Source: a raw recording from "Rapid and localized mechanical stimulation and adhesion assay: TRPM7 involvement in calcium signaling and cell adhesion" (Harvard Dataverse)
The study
The authors built a device that vibrates a soft gel close to a cultured human umbilical vein endothelial cell (HUVEC), and filmed intracellular calcium before and afterwards. One series varies the gel coating; the other compares siRNA against the ion channel TRPM7 with non-targeting siRNA.

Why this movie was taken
It is one of many single-field recordings made to compare conditions, not chosen for what it shows. This cell belongs to the non-targeting siRNA control (siRNA given 2 days earlier), on fibronectin-coated 20 kPa polyacrylamide at 37 °C. Left: DIC. Right: the same field as the YPet/ECFP ratio of the Cameleon calcium sensor (higher = more calcium); log colour scale from blue (<=1.5) through cyan (2.0), green (2.7) and yellow (3.7) to red (>=5). Brightness follows sensor fluorescence; colour in dim areas is unreliable. 40x widefield; pixel size not recorded (about 0.4 µm, inferred). 21 unevenly spaced frames over 410 s: every 30 s to 120 s, then from 186 s every 6-10 s to 290 s, then every 30 s. The stimulus (about 207 Hz, probe about 6 µm from the cell edge) fell in the unfilmed gap between frames 5 and 6; probe position is not logged. Fluorescence was smoothed and background-subtracted, with no bleach or drift correction.

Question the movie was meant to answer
Does the calcium signal in this control cell differ before and after the vibration, and if so, when and where?

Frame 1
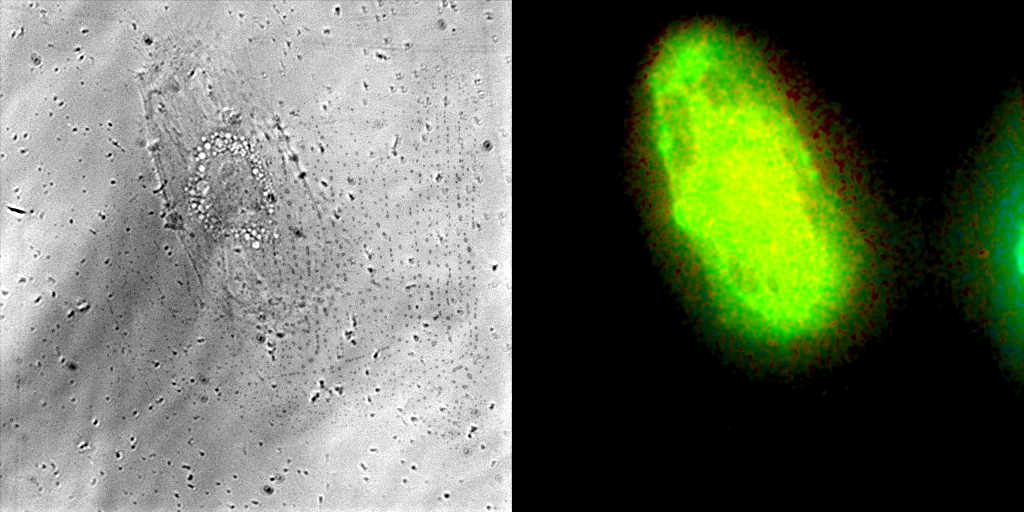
This single endothelial cell is spread on fibronectin-coated soft gel, where integrins couple the matrix to actin, so movement of the gel should pull on its membrane and cytoskeleton. Endothelial cells normally keep cytosolic calcium near 100 nM by pumping it out of the cell and into the ER. Force can raise it through mechanosensitive channels; with the group's earlier gel vibrator, HUVEC responses needed external calcium, and their spread through the cell needed ER stores and phospholipase C [PMC3203865]. HUVECs express TRPM7 [PMC3606311]. Because the siRNA is non-targeting, it should still be present, and the coming vibration tests whether this intact machinery responds.

Before any stimulus, the cell is elongated and adherent, with fine streaks along its long axis that are probably stress fibres or membrane folds. A ring of round, refractile vesicles, either lipid droplets or vacuoles, surrounds what is likely the nucleus; they may reflect stress from culture or transfection, but DIC cannot identify them. Cameleon reports a ratio of about 3.4 in the thick centre and 3.2 at both ends, with no discrete hotspot or wave. The neighbour at the field's edge reads lower. Without calibration, and from one time point, I cannot tell whether this cell is at rest or already has elevated calcium; the following pre-stimulus frames must set its baseline.

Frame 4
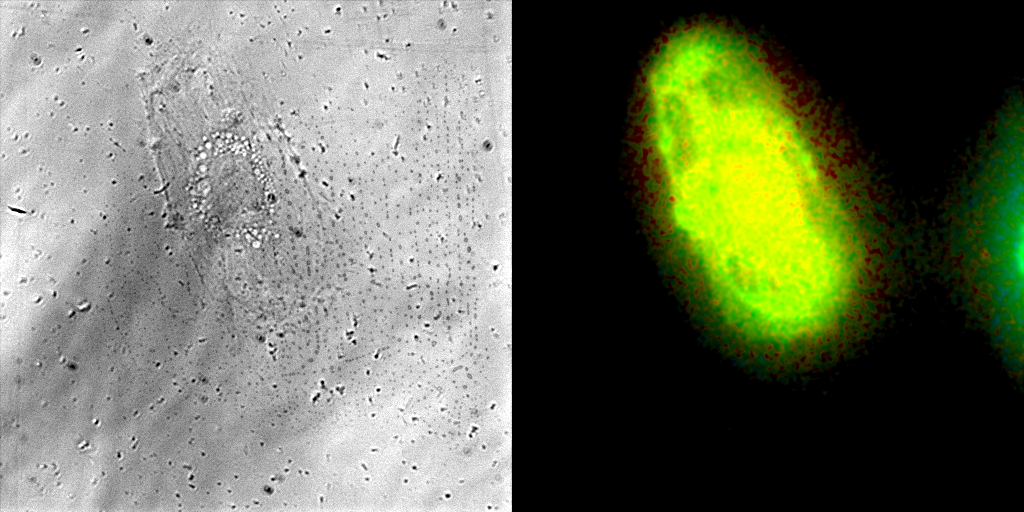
The cell's Cameleon ratio rises slightly before any vibration, then holds. It goes up about 5% almost everywhere at once, from about 3.4 to 3.6 in the centre and from 3.2 to 3.3 at both ends. Most of this comes in the first 30 s, and nothing further is gained between 60 and 90 s. By the schedule this fourth frame is at 90 s, still pre-stimulus.

Spontaneous IP3-driven release in endothelial cells usually gives spikes or travelling waves lasting seconds to tens of seconds. A small rise shared equally by both ends and the centre, without a front or hotspot, better fits entry or leak briefly outpacing extrusion over the whole membrane, although sampling this sparse could miss a fast wave. A pH change, uneven bleaching of YPet and ECFP, or a response to the imaging light could also shift the ratio. The neighbour does not follow, and the one other control cell I could compare from the same day stays within about 1% over the same two minutes, so a drift common to every cell is unlikely.

The cell's outline and perinuclear vesicles hold steady, so there is no visible contraction or detachment. Its baseline is not perfectly flat, so any later change must be judged against a drift of about 5%.

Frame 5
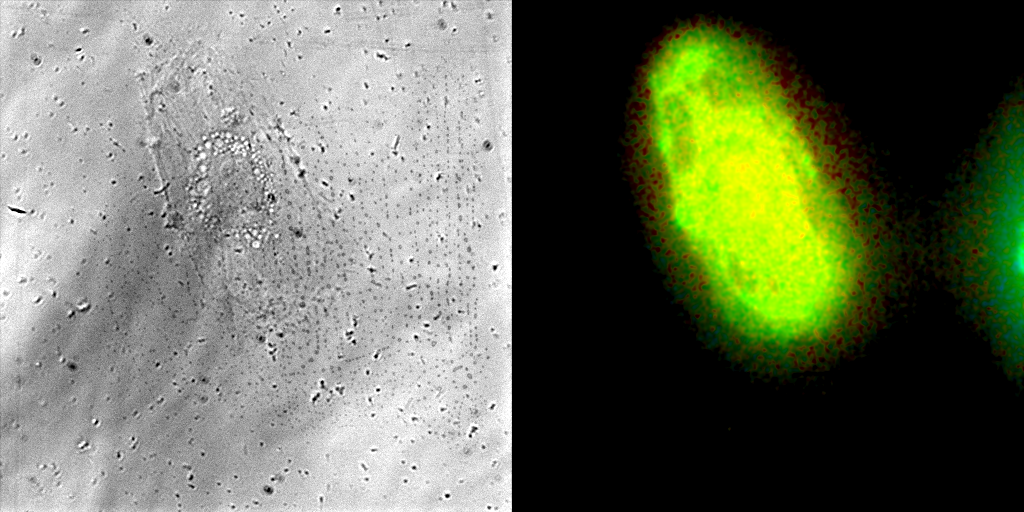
The cell's calcium has stopped rising and slips back slightly, so this last pre-stimulus frame gives a usable reference for the vibration. Cameleon reads about 3.5 in the centre and 3.3 at both ends, roughly 1% below the previous frame in every region. By the recording schedule, this fifth frame falls at 120 s.

The turn from a small rise to a slight fall fits calcium entry or leak coming back into balance with extrusion and ER uptake, but a sensor drift that settles would look the same. A sustained rise driven by store-operated entry now seems less likely, although a brief spike between frames could have been missed.

The perinuclear vesicles and the cell's outline are unchanged, so there is no sign that it is contracting or detaching. The neighbour remains lower and steady. Both ends start from the same level, so a response to vibration should stand out as a clear departure from this near-plateau, and a local one as a difference between the two ends.

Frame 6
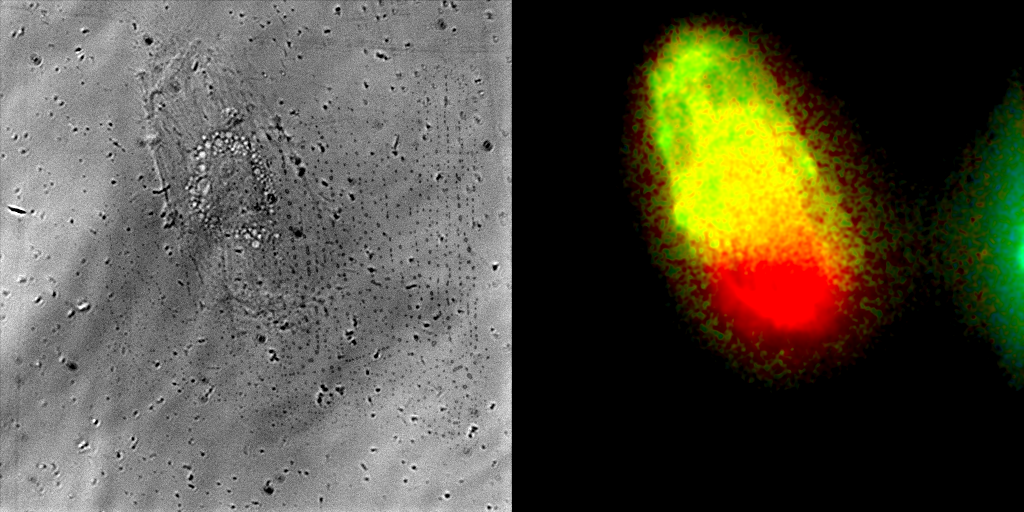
The cell now answers with a large calcium rise centred on its lower end, the end where the gel was disturbed. Cameleon there jumps from about 3.3 to 5 or more, the top of the scale, so the true peak is hidden. The rise fades toward the nucleus, which is up only from about 3.5 to 3.8, while the far upper end is about 4% above its reference. The neighbour barely changes, which argues against a field-wide artefact. By the schedule this frame is at 186 s, the first after vibration.

DIC supports a mechanical origin. Across the unfilmed gap, debris on the gel just beyond the lower end has been shifted and rearranged, and the cell's lower margin has been redrawn with a new dark ridge, while the upper cell, the vesicle ring and gel elsewhere change far less. The probe therefore probably worked beside this end, though it is not seen.

A steep gradient like this fits calcium entering or being released at the strained end while buffers and pumps limit its spread. Stretch-activated entry, possibly through TRPM7, ER release through IP3 receptors, or a small membrane tear could each produce it. The sensor-filled outline is intact, so no large rupture has emptied the cell. One frame cannot distinguish a standing local rise from a wave beginning to travel.

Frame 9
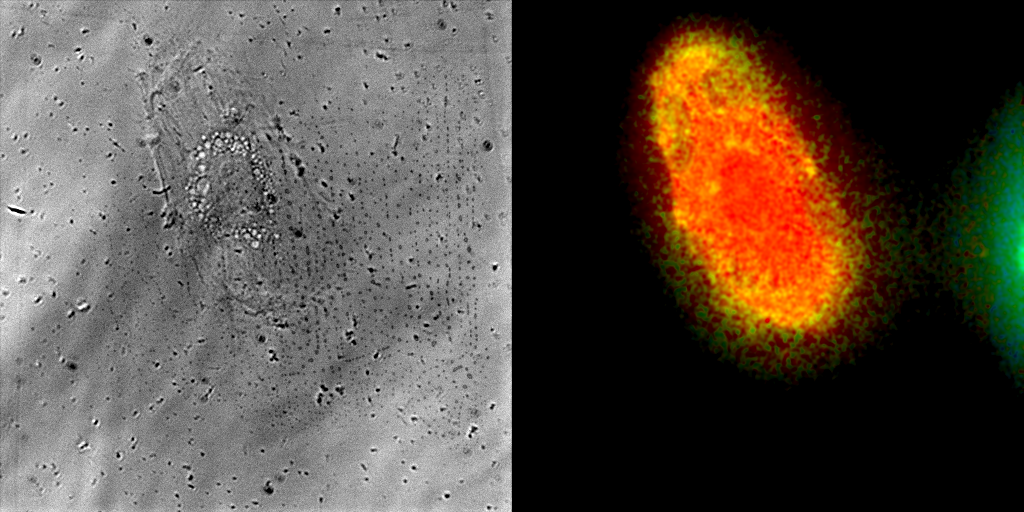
The cell's local calcium rise has become a whole-cell response. The saturated zone first grows from the lower end toward the nucleus, the cell's mean ratio peaks at 200 s, and the far upper end is still climbing at 210 s, from about 3.4 to 4.2. The lower end meanwhile falls from saturation to about 4.3. A given level of calcium moves up the cell at about 4 µm/s if the inferred scale is right, crossing it in the 24 s between frames 6 and 9.

This spread settles the earlier question: the rise was not a standing local one. The far end rises smoothly rather than in a sharp front, so buffered diffusion may carry part of it, but the distance and speed suggest a relay. In HUVECs vibrated in this way, gel strain is negligible at the cell edge farthest from the probe, and emptying ER stores or blocking phospholipase C leaves mostly local responses [PMC3203865]. IP3-driven ER release is therefore the likely relay here, though this movie does not measure it. Clearance where the rise began suggests that the source there has slowed, making a persistent membrane tear less likely, though one that resealed remains possible.

The ratio is now highest across the thick centre. The ring's interior and the cytoplasm around it rise together, so nothing marks out the nucleus as special. The neighbour shows no matching rise. The disturbed lower margin keeps reshaping slightly, without visible retraction.

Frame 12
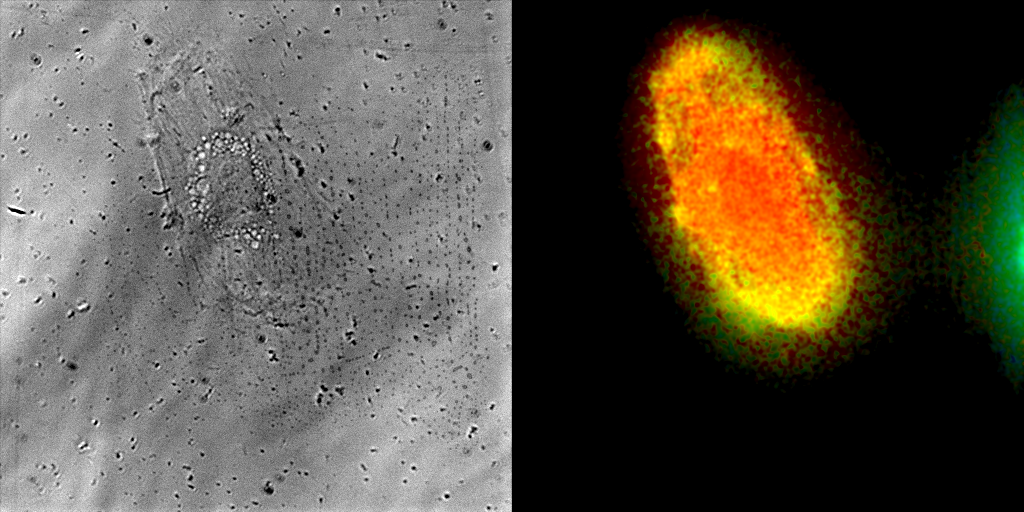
The cell is now in recovery, clearing calcium fastest where the rise began. Cameleon falls from about 4.3 to 3.9 at the lower end, still well above its pre-stimulus 3.3, and from about 4.7 to 4.5 in the centre. The upper end barely changes, at about 4.1-4.2, so the original gradient has reversed. Most of the decline comes early, and the last step is small. By the schedule this spans 30 s, from 210 to 240 s (frames 9 to 12).

Continued extrusion at the origin means the source there has at least weakened, which argues further against an open membrane tear. Plasma-membrane and ER pumps may clear the lower end ahead of the rest because they had a head start, or because local stores are depleted. The plateau at the upper end, where the rise arrived last, could mean that ER release there is still matching removal, or that calcium is still arriving from the fuller centre. The ring's interior falls in step with the cytoplasm around it, so slow drainage of the nucleus is not needed to explain the high centre. The slowing may reflect continued store-operated entry, or a sensor near saturation that lags the true fall.

The neighbour stays low and the cell's outline holds, so this is not a field-wide shift or visible contraction.

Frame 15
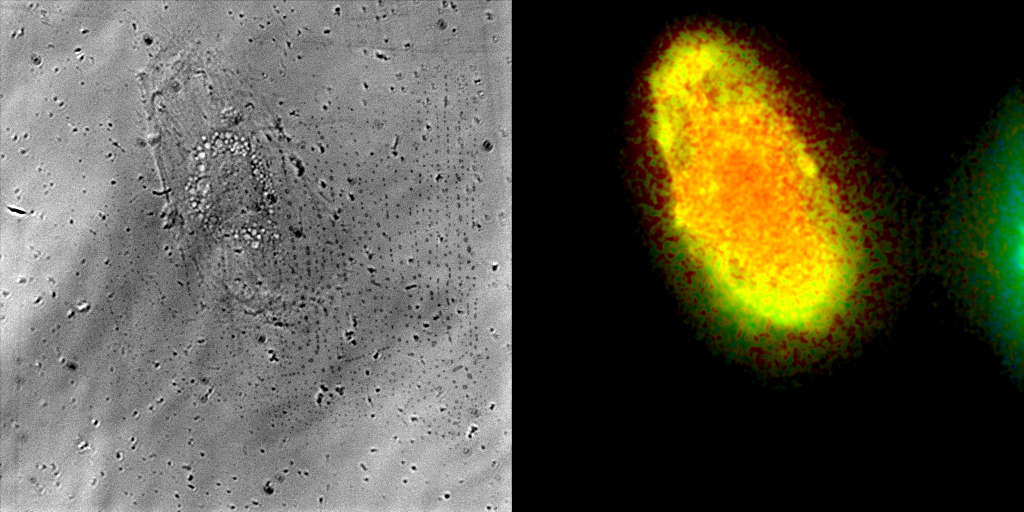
The cell now clears calcium along its whole length, and faster than in the previous 30 s: its mean ratio drops from about 4.2 to 4.0, compared with 4.5 to 4.2 before, which is the larger fall once the nearly flat last steps of that interval are counted. Cameleon falls from about 4.5 to 4.2 in the centre and from about 3.9 to 3.6 at the lower end, still roughly 10% above its pre-stimulus 3.3. The upper end, which had held a plateau, now declines most, from about 4.1 to 3.8. By the schedule this covers 240 to 270 s (frames 12 to 15).

End of the upper-end plateau suggests that release or inflow there has stopped, leaving pumps unopposed throughout the cell. All regions now lose a similar fraction, about 7-8%, so thick centre, presumed nucleus and thin margins empty together rather than the centre draining last. This argues against a fixed store-operated plateau, though weak entry could still be slowing recovery. The sensor is also less saturated at these levels, so an unchanged pump rate could appear as a faster fall, and the rate cannot be read directly.

No second wave appears, the neighbour stays low, and the cell's outline and vesicles hold steady, consistent with a reversible response rather than lasting injury.

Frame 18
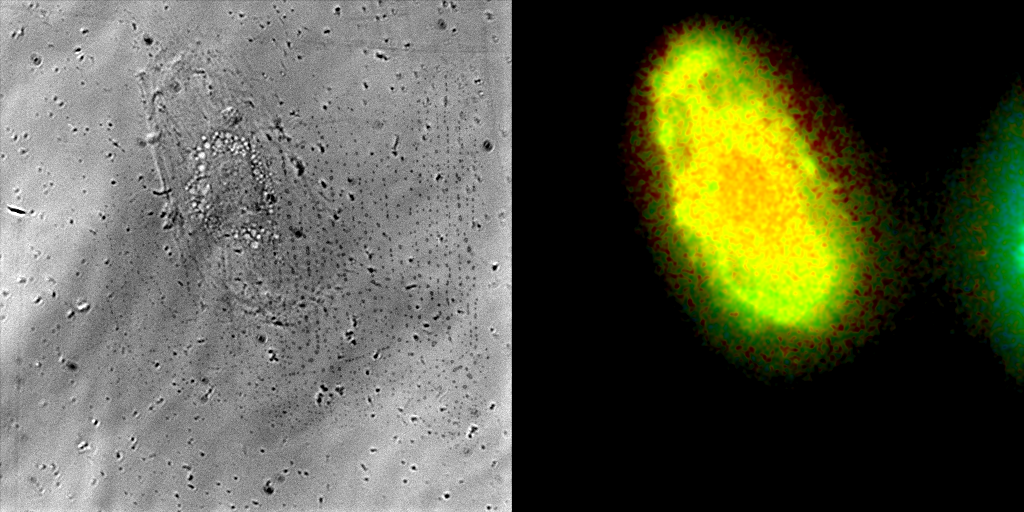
The cell is still pumping calcium down everywhere, and the rate is easing. Cameleon falls from about 4.2 to 3.9 inside the vesicle ring, from 3.8 to 3.6 at the upper end, and from 3.6 to 3.4 at the lower end, which remains about 5% above its pre-stimulus 3.3. By the schedule, these frames (15 to 18) run from 270 to 320 s. The larger last step spans 30 s rather than 10, so clearance has slowed rather than sped up.

The zone standing out as high has shrunk toward the presumed nucleus, but that region also read slightly high at rest. Measured against its own baseline, the ring's interior is about 10% up, the same as the surrounding cytoplasm and the upper end; only the lower end is further along. The shrinking patch is therefore the resting pattern returning, not a nucleus that drains slowly. In HeLa cells, too, nuclear and cytosolic calcium signals follow closely similar kinetics [PMC8467696]. Continued decline further weakens sustained entry, whether store-operated or through a tear.

No new wave or contraction appears, and the neighbour stays low.

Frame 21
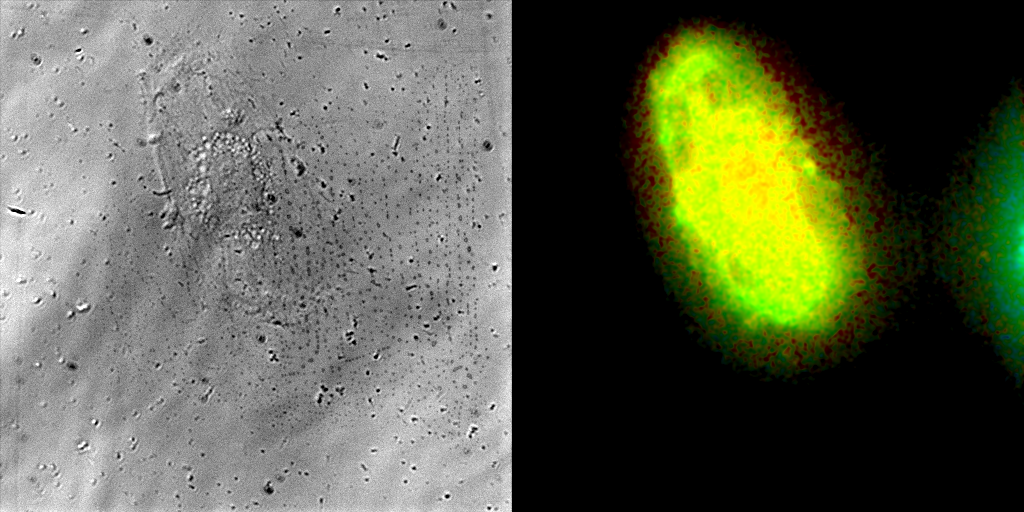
The cell has nearly restored its pre-stimulus calcium, with removal slowing as the excess runs out. Cameleon falls from about 3.9 to 3.7 inside the vesicle ring, mostly in the first step, and to about 3.4 at the upper end and 3.3 at the lower end. By the schedule this covers 320 to 410 s. The lower end is within about 2% of its reference, while the centre and upper end remain 4-5% above theirs, a residue no larger than the pre-stimulus drift. Pumps probably balance leak and residual entry again. Bleaching could exaggerate the return, but an unresponsive cell recorded the same day held its ratio within 1% for 410 s, so the effect is probably small.

This control cell's calcium therefore does differ after vibration: a rise already saturating the scale at its lower end by 186 s, whole-cell spread within about 30 s, then recovery over minutes. The rise was first seen at the end where the cell margin and nearby gel debris had been displaced, which ties it to the probe better than timing alone and makes a coincidental spontaneous wave less likely. Local stretch-activated entry followed by ER release remains plausible, but the unfilmed gap hides the onset, and one cell cannot implicate TRPM7. The cell stays attached without visible contraction; its lower margin keeps the altered contour it had after the stimulus. No second wave appears.

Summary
Cytosolic calcium in this endothelial cell reflects entry and ER release set against pumping out of the cell and into the ER. Times below follow the recording schedule.

Before vibration, Cameleon's ratio rose about 5% everywhere, mostly in the first 30 s, and levelled off near 3.5 centrally and 3.3 at both ends. At 186 s, the first frame after the stimulus, calcium was at or above the scale's top at the lower end, while the far upper end was near baseline. Debris on the gel just beyond that end, and the cell's own lower margin, had been displaced across the gap, so the probe probably worked there. The cell's mean peaked at about 200 s, and by 210 s the rise had reached the whole cell as the lower end began to clear. Earlier work with this kind of device found that HUVEC responses need external calcium, and that their spread needs ER stores and phospholipase C [PMC3203865]. The same sequence is plausible here, but neither step was measured.

Pumps then outpaced the sources. The lower end recovered first, the upper end held a plateau until about 240 s, and then all regions fell together. By 410 s the ratio was about 3.7 centrally and 3.3-3.4 at the ends, within 5% of the last pre-stimulus frame. The cell stayed attached, without visible contraction.

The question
Yes, calcium differs after vibration. Frames 1-5 (0-120 s) show only a small early rise that stops. Frame 6 (186 s) shows a large rise at the lower end, frames 6-9 its spread through the cell, and frames 9-21 recovery to near baseline by 410 s. The partly visible neighbour shows no matching change, which argues against a field-wide artefact.

The movie answers clearly that a transient occurred and where it was first seen, and the displaced margin and debris link that place to the probe. It answers only partly when and why. Onset lies in the unfilmed gap, the peak is clipped, and placing the probe cannot be separated from vibrating it. A coincidental spontaneous wave is less likely but not excluded. This cell alone cannot implicate TRPM7: of three other non-targeting cells compared, one responded strongly throughout, one gave a small rise strongest at one end, and one only a slow rise of about 8%, while a single TRPM7-siRNA cell from the same day did not respond.

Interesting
1. The calcium gradient reverses: the lower end rises first and recovers first, while the upper end plateaus. The source at the strained end may close early, its local stores may empty, or late ER release may sustain the far end. The reversal is well supported, the cause is not. Faster imaging with an ER calcium sensor, with and without external calcium or IP3-receptor block, could separate these.

2. The presumed nucleus shows no separate timing. Inside the vesicle ring the ratio keeps about the same small excess over surrounding cytoplasm during recovery as at rest, so calcium probably equilibrates across the nuclear pores within the frame interval, and a calcium-dependent transcription signal would follow the cytosol. Confidence is moderate, because widefield light mixes nucleus and cytoplasm. Nuclear-targeted and nuclear-excluded sensors, imaged confocally, would test it.

3. The cell reads about 3.3 at rest, while three other non-targeting cells and one TRPM7-siRNA cell read 1.9-2.4 and stayed flat before their stimulus. It may be stressed or primed, which could favour its large response, but sensor expression, background or pH could differ. Confidence that it starts high is good, and in the reason low. Calibrating each cell, recording unstimulated controls and staining the vesicles for lipid or lysosomes would help.

